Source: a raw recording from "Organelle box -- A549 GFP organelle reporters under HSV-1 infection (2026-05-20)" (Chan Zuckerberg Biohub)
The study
Live A549 human lung adenocarcinoma cells, each well carrying one GFP-tagged organelle marker, are left uninfected or given mCherry-tagged herpes simplex virus 1 (HSV-1) at MOI 3 and imaged on a spinning-disk confocal. For this marker there are 15 infected fields (B3) and 9 uninfected fields (A3).

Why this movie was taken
It is one recording of a collection pairing organelle reporters with label-free imaging during infection; it was not chosen for what it shows. This is an infected-well field. Top left: GFP-LAMP1 (lysosome marker), a maximum projection that may not span the whole cell depth. Top right: label-free phase reconstructed from brightfield, one plane. Bottom left: viral mCherry, which fills infected cells, one plane. Bottom right: Hoechst (DNA), one plane. Eight frames, at 0, 3, 6, 9, 12, 15, 18 and 21 h after virus addition; 0.349 µm per pixel. Cells can move, divide or detach unseen between frames. Fluorescence is reduced in size, with gamma 0.7 and fixed contrast; the brightest parts can saturate. Bleaching, drift and focus are uncorrected. Fields of one well may overlap and are not independent replicates.

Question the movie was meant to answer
Do the LAMP1 signal, cell shape, nuclei and viral mCherry change over 21 h after virus addition, and if so, when and in which cells?

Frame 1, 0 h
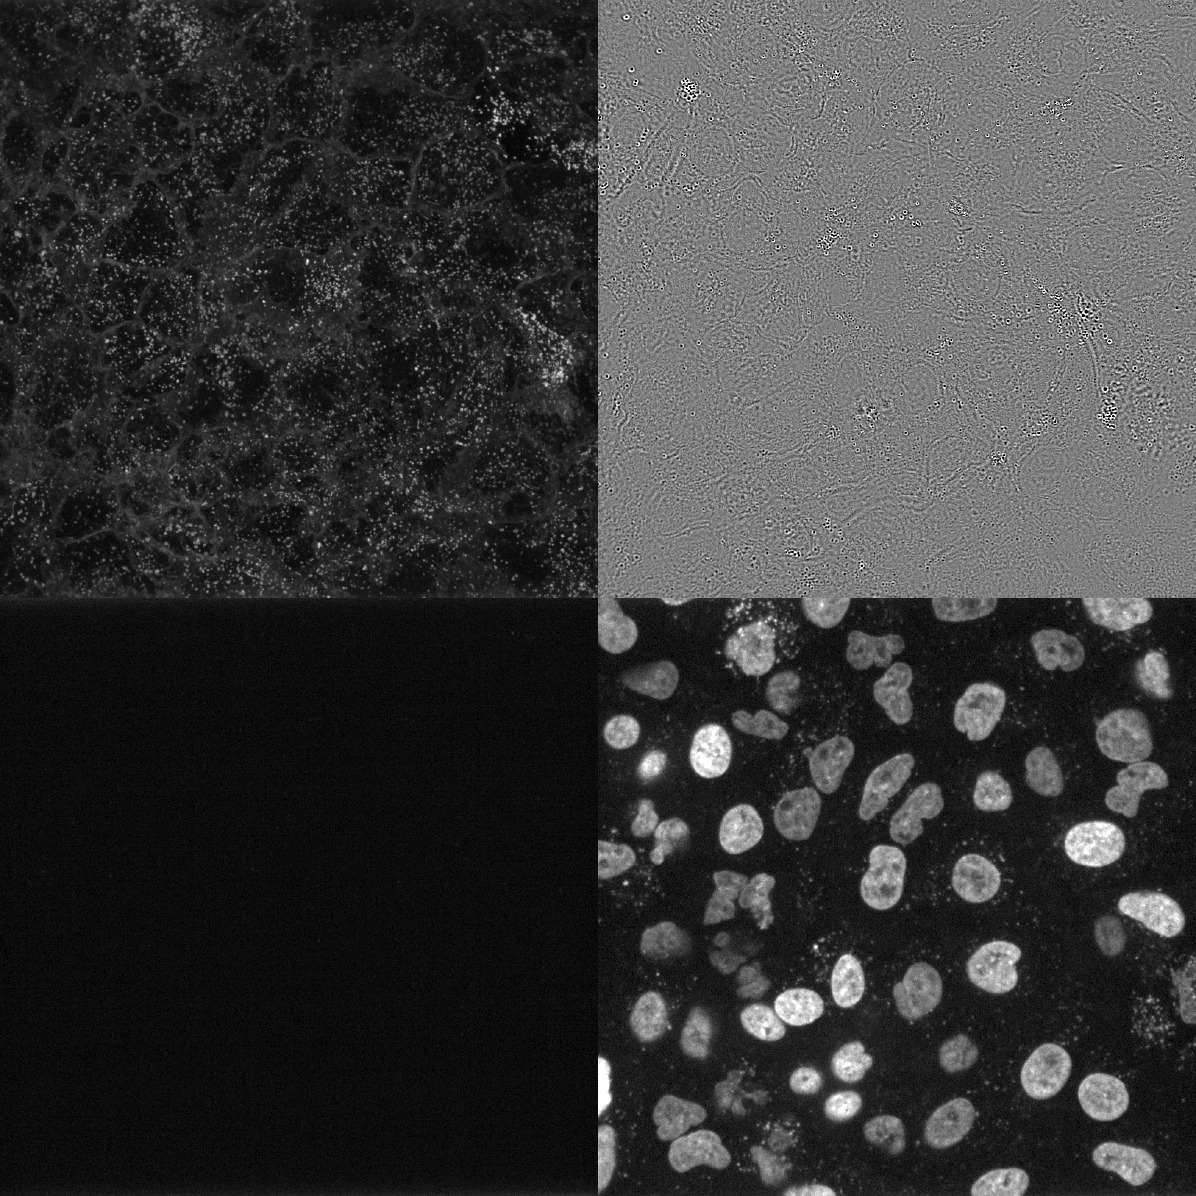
These A549 cells, a lung epithelial cancer line, form a nearly confluent sheet, and each carries GFP-LAMP1, a heavily glycosylated protein of the late endosome and lysosome membrane. Lysosomes break down endocytosed and autophagic cargo, and motors carry them along microtubules between the cell centre and the periphery. HSV-1 is known from other work to fuse with the plasma or endosomal membrane, travel along microtubules to the nucleus, replicate its DNA there and rework host membranes to envelope new virions. The experiment asks whether lysosomes, nuclei and cell shape change as viral mCherry builds up.

At 0 h no cell shows mCherry above background, as expected before viral genes are expressed; this cannot show which cells have taken up virus. LAMP1 marks many small, separate lysosomes spread through the cytoplasm around dark nuclear areas, with faint signal along cell borders, probably from surface LAMP1. A few cells already hold dense lysosome clusters; the one near the top edge also has Hoechst-positive specks around its nucleus, perhaps dye or DNA held in lysosomes. Most nuclei are oval with textured chromatin, but several are lobed or fragmented-looking, so such shapes cannot later be credited to infection alone.

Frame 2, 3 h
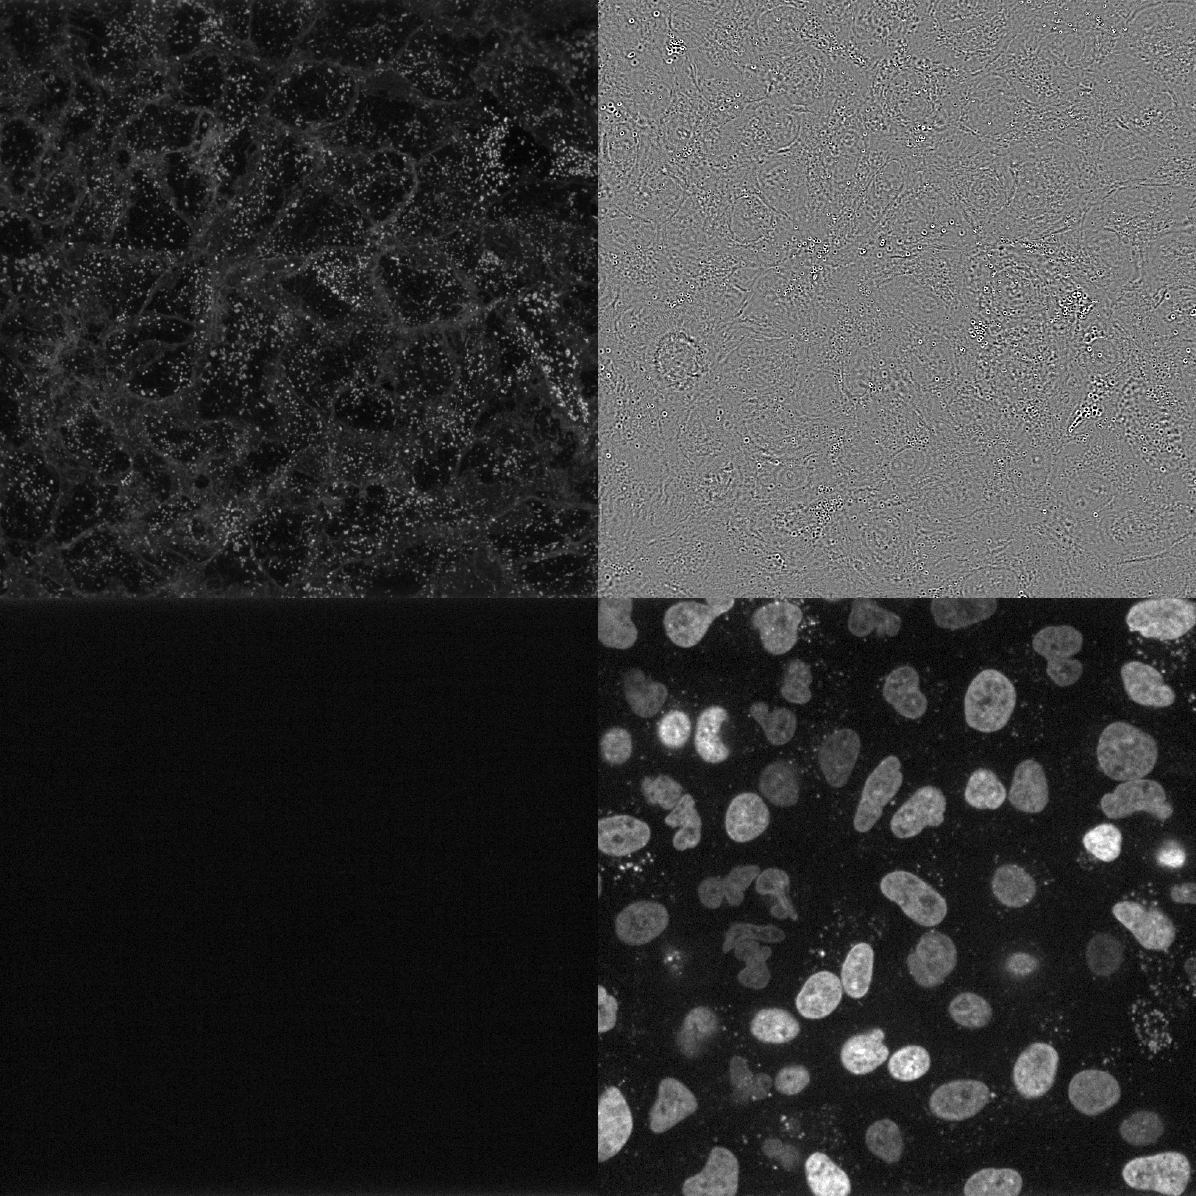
The cells are probably in the entry and early-gene phase of infection, but nothing here shows it yet: viral mCherry is still at background in every cell. In other HSV-1 infections the first viral genes switch on within a few hours, while reporter protein takes longer to build up and mature, so this silence does not mean that the cells escaped infection.

Lysosomes remain small, separate LAMP1 puncta around dark nuclear areas, with the dense clusters toward the right edge still present, so there is no sheet-wide collapse or dispersal. LAMP1 along cell borders looks somewhat clearer, which could mean more surface LAMP1 or just a shift in focus.

The sheet is mobile, with many nuclei displaced or turned. One large, bright oval nucleus on the right is replaced by a compact bright one with another nearby, possibly daughters of an unseen division. Lobed nuclei persist, supporting their origin before infection had any visible effect.

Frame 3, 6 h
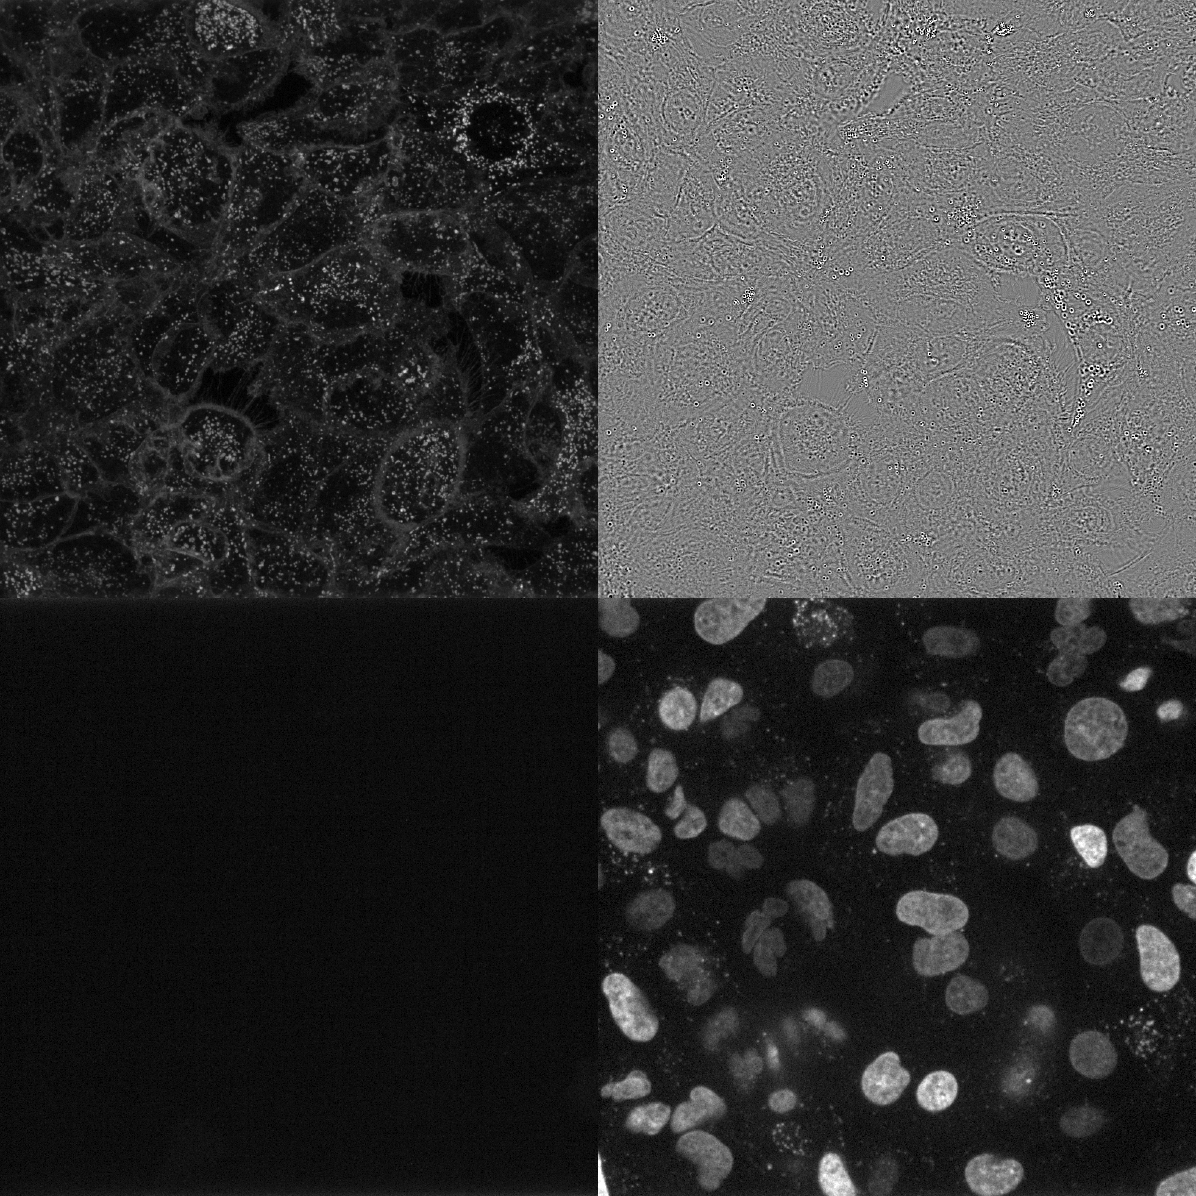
The sheet is starting to lose cohesion: some A549 cells are pulling away from their neighbours and a few are probably rounding up. Small gaps, about 1% of the field, now open between cells in both LAMP1 and phase, and fine LAMP1-positive strands cross some of them, probably retraction fibres left attached as the cell edges withdraw. Two cells low in the sheet have smooth, curved LAMP1 borders enclosing dense lysosomes, and nuclei beneath them are blurred, as if lifted out of the plane. Uninfected cells, plated more sparsely, are spreading and closing their gaps over the same hours, so the virus is a likely cause, although mitosis or migration could still explain single cells.

Around one large, round nucleus, lysosomes that flanked it on two sides now form a ring, perhaps by transport inward or as the cell contracts. Elsewhere they remain scattered. The first viral mCherry is just emerging as a very faint rise in two cells, one low on the left and one at the right edge. The cells bordering gaps are otherwise still dark, so most of these shape changes precede detectable reporter.

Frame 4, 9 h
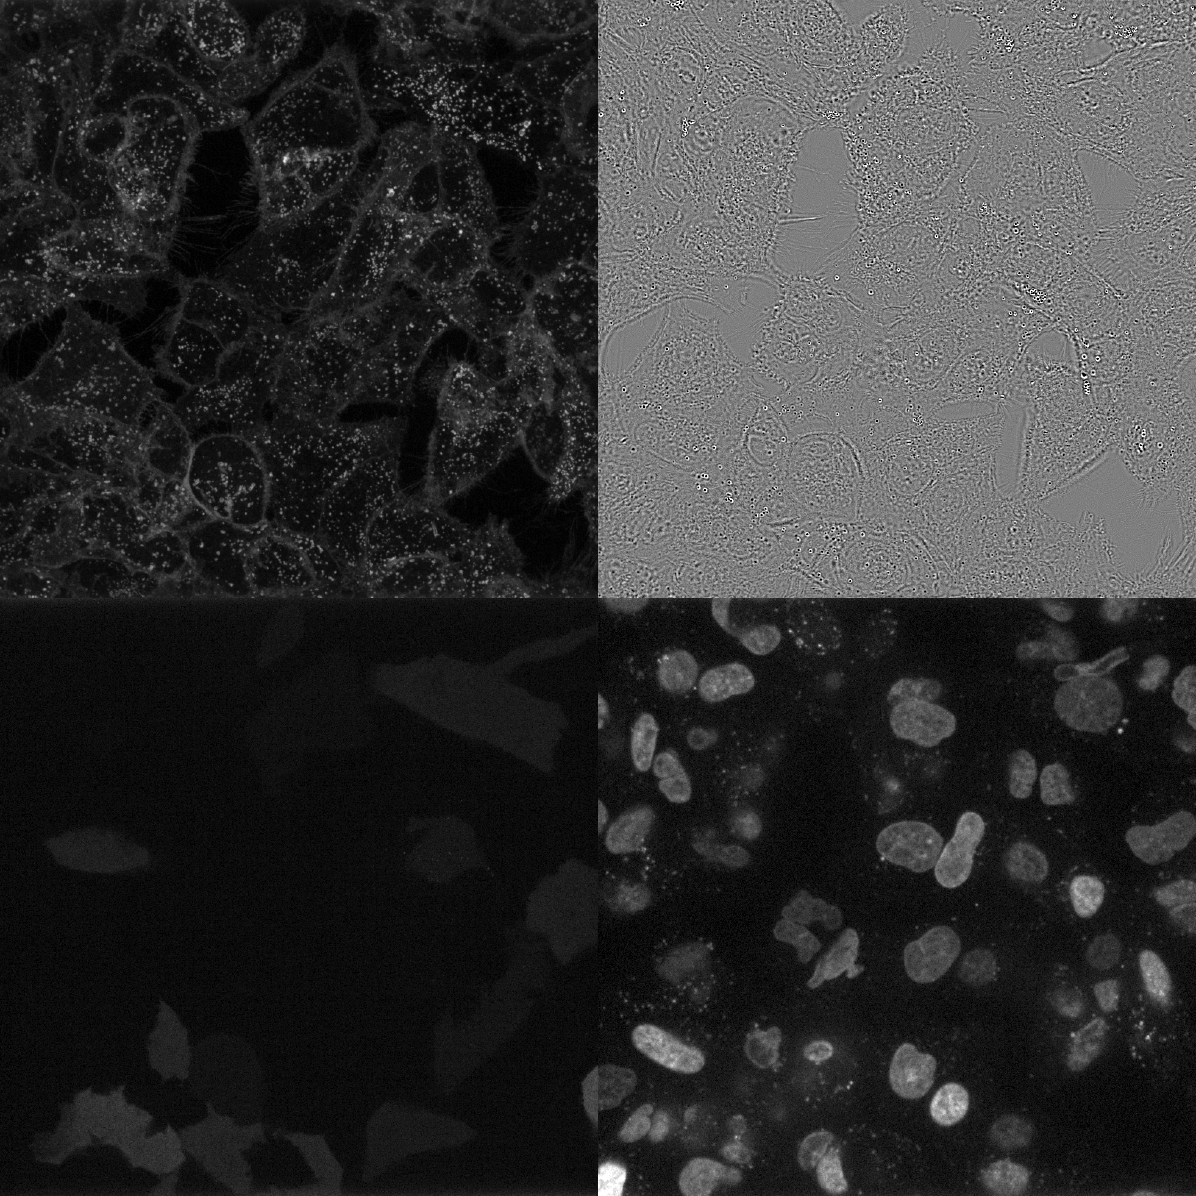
Viral gene expression is now plain: roughly a dozen A549 cells have accumulated mCherry, brightest in a rounded cell at the lower right edge and next in a group low on the left, while many neighbours remain near background. In other HSV-1 infections, onset of reporter expression differs by more than 3 h between cells even in a synchronised inoculation [PMC5671993], so dark cells are not necessarily uninfected. One faintly positive cell right of centre already carries a few mCherry specks near its edge, the first sign of reporter gathered in discrete structures.

Some nuclei now have hollow-looking interiors and brighter Hoechst rims, including a thin, elongated nucleus within a strip of mCherry and a small one beneath the rounded cell low in the sheet, which is faintly mCherry-positive. In other HSV-1 infections, expanding viral replication compartments push host chromatin to the edge [PMC6832731]; that is probable here, though dying cells can look similar.

Cells continue to retract, widening the gaps to about 9% of the field, but some gap-bordering cells show no clear mCherry. The lysosome ring around the large, round nucleus has dispersed as that cell became mCherry-positive, so the earlier ring was transient, not lasting perinuclear collapse. Most lysosomes remain scattered, with a few juxtanuclear clusters.

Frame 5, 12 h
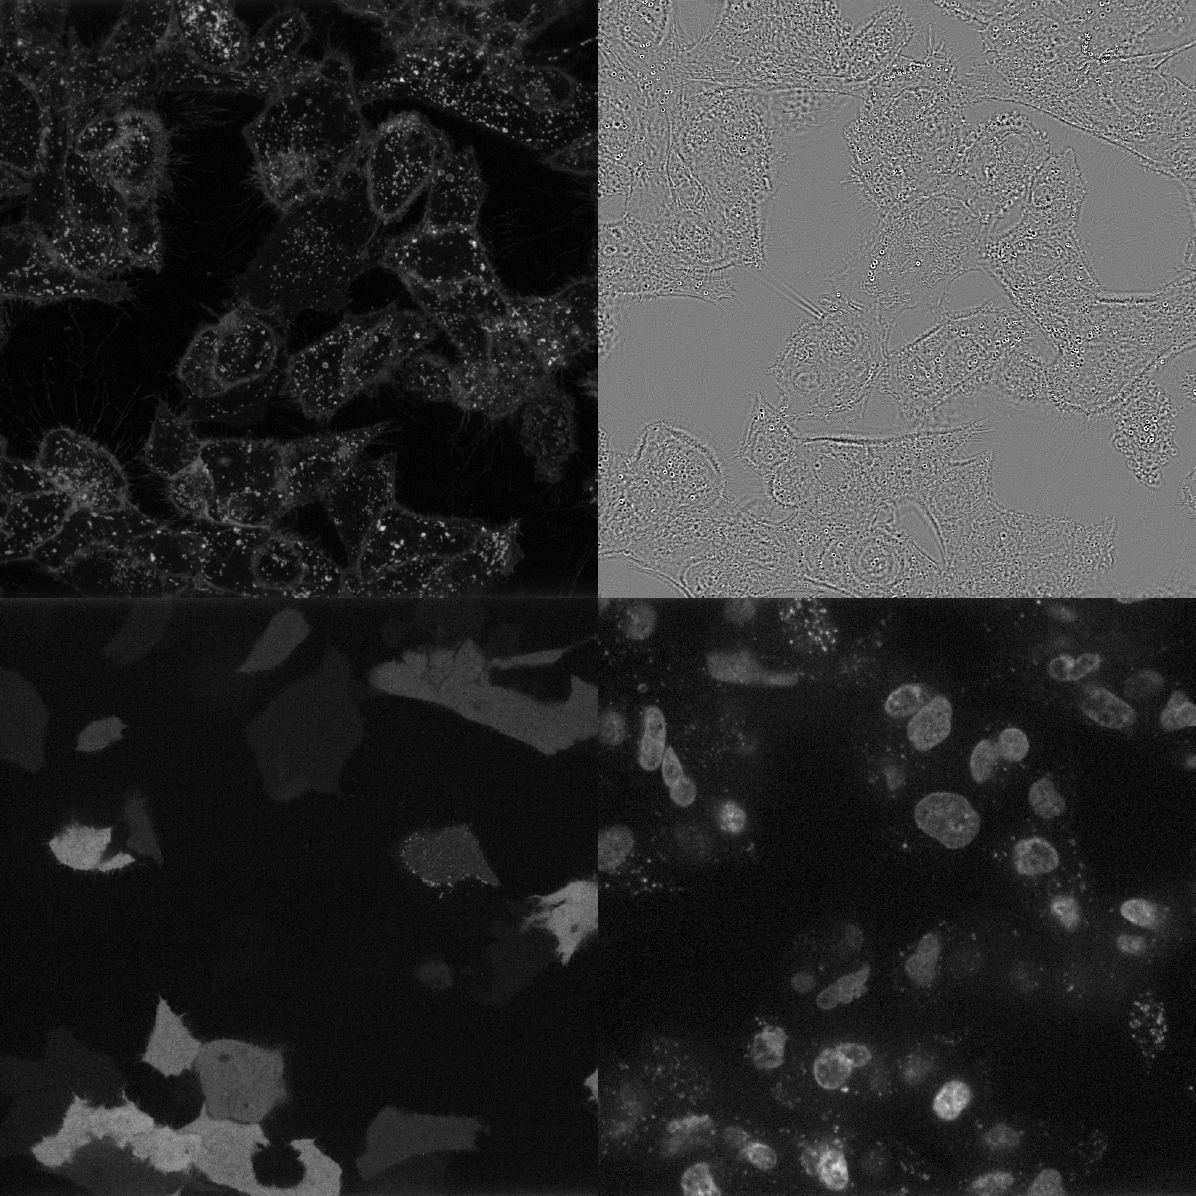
Infection is now advancing on two fronts: viral protein is building up cell by cell, while the sheet breaks into islands. mCherry has risen strongly in the low-left group, in a cell at mid-left and in one at the right edge, yet others stay faint or dark, so expression remains unsynchronised. The faintly speckled cell right of centre is brighter, and its mCherry specks now line its borders, probably concentrated or vesicle-held reporter. Its nucleus, evenly textured before, has a bright Hoechst rim and patchy interior, strengthening the case for chromatin displaced by viral replication compartments. Many in-focus nuclei also present smaller outlines, about 190 µm² against 240 µm² at the start, which uninfected nuclei do not; nuclei lifting out of the plane could contribute.

Retraction is at its fastest: bare substrate grows from 9% to 27% of the field, leaving LAMP1-positive fibres fanning across it. mCherry-dark cells border gaps too. One of them, small and vesicle-filled toward the right, is now isolated; the speckled Hoechst that marks it has been there since the first frame, so this feature is not an effect of the infection.

The smooth, rounded cell low in the sheet has become polygonal as its mCherry rose, so rounding can relax, at least for a time. Lysosomes form coarser clusters in some low cells but stay scattered in most.

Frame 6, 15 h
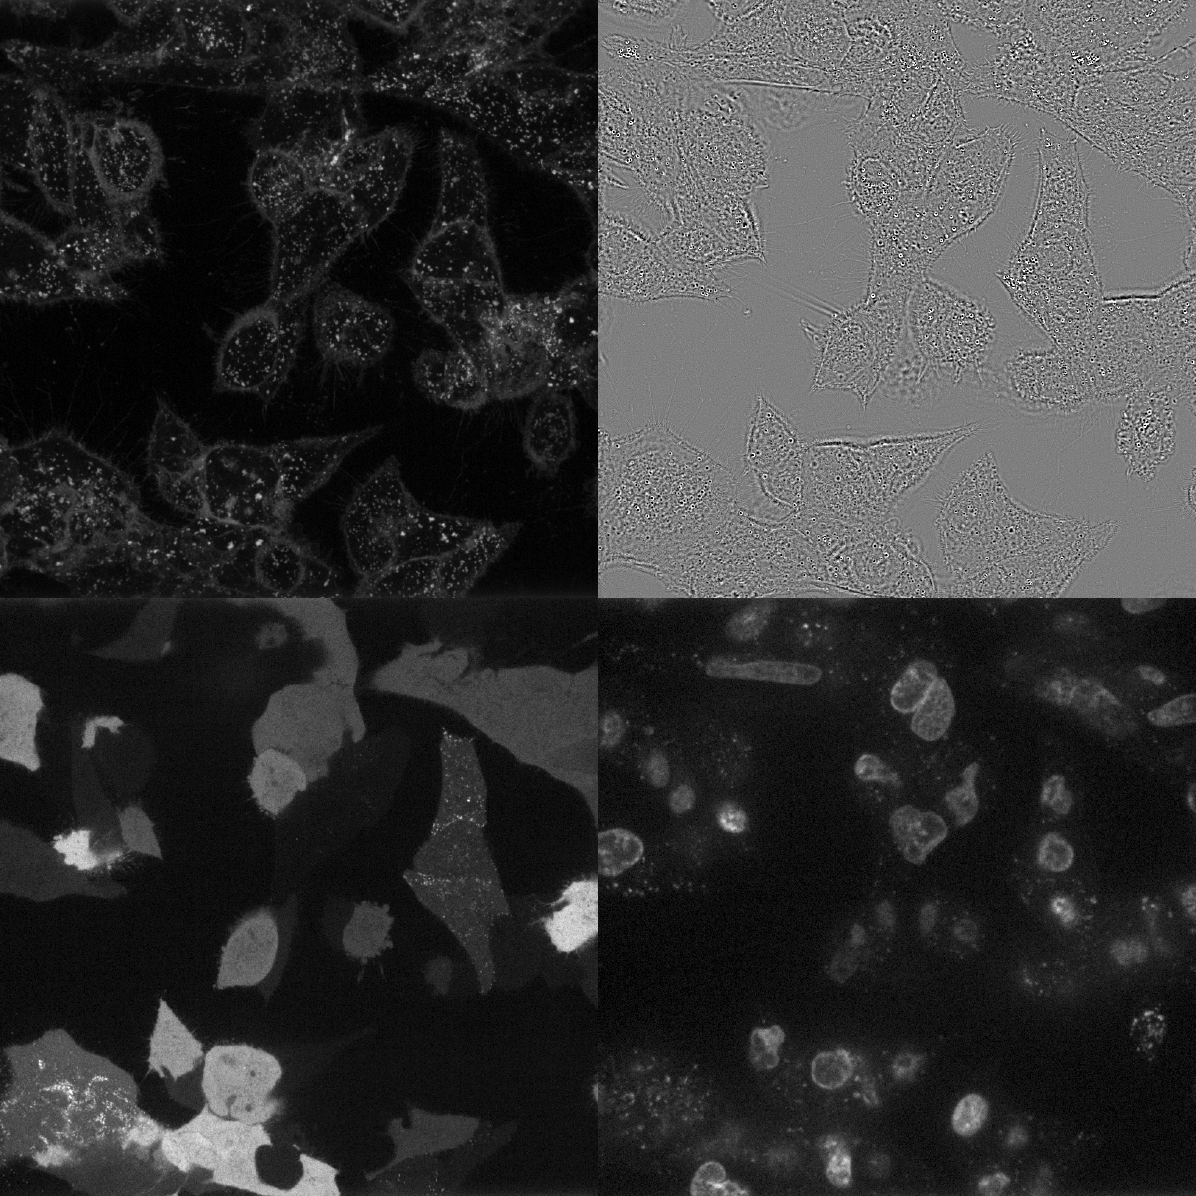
The infection is spreading into more expressing cells, and late-stage behaviour is starting. mCherry has risen in a cluster at upper centre and in cells at the left edge, mid-field and low in the sheet, although some neighbours remain dim. Two central cells that were dark 3 h ago now express it, and one of these has pulled in its edges, rounded up and put out small blebs, so contraction and reporter appear here within the same interval.

The speckled signal right of centre now extends across several LAMP1-outlined cells, with mCherry specks lined up along the borders between them; the cells joining in were dark 3 h earlier. In other cell types, HSV-1 particles leave one by one at preferred sites and build up at cell-cell contacts, and in non-neuronal cells this does not require gE/gI [PMC10883806]. This may therefore be virus or reporter-bearing vesicles gathering for cell-to-cell spread; single particles cannot be identified here.

Low on the left, separate bright and faint cells have given way to one broad, intermediate mCherry area with bright streaks, and LAMP1 borders inside it are hard to find. Cell fusion could mix their contents this way, but overlap is possible.

More nuclei show bright rims and cleared interiors, including one of the pair at upper centre. Lysosomes stay mostly scattered, coarser in the low-left area. The speckled, vesicle-filled cell at right remains attached.

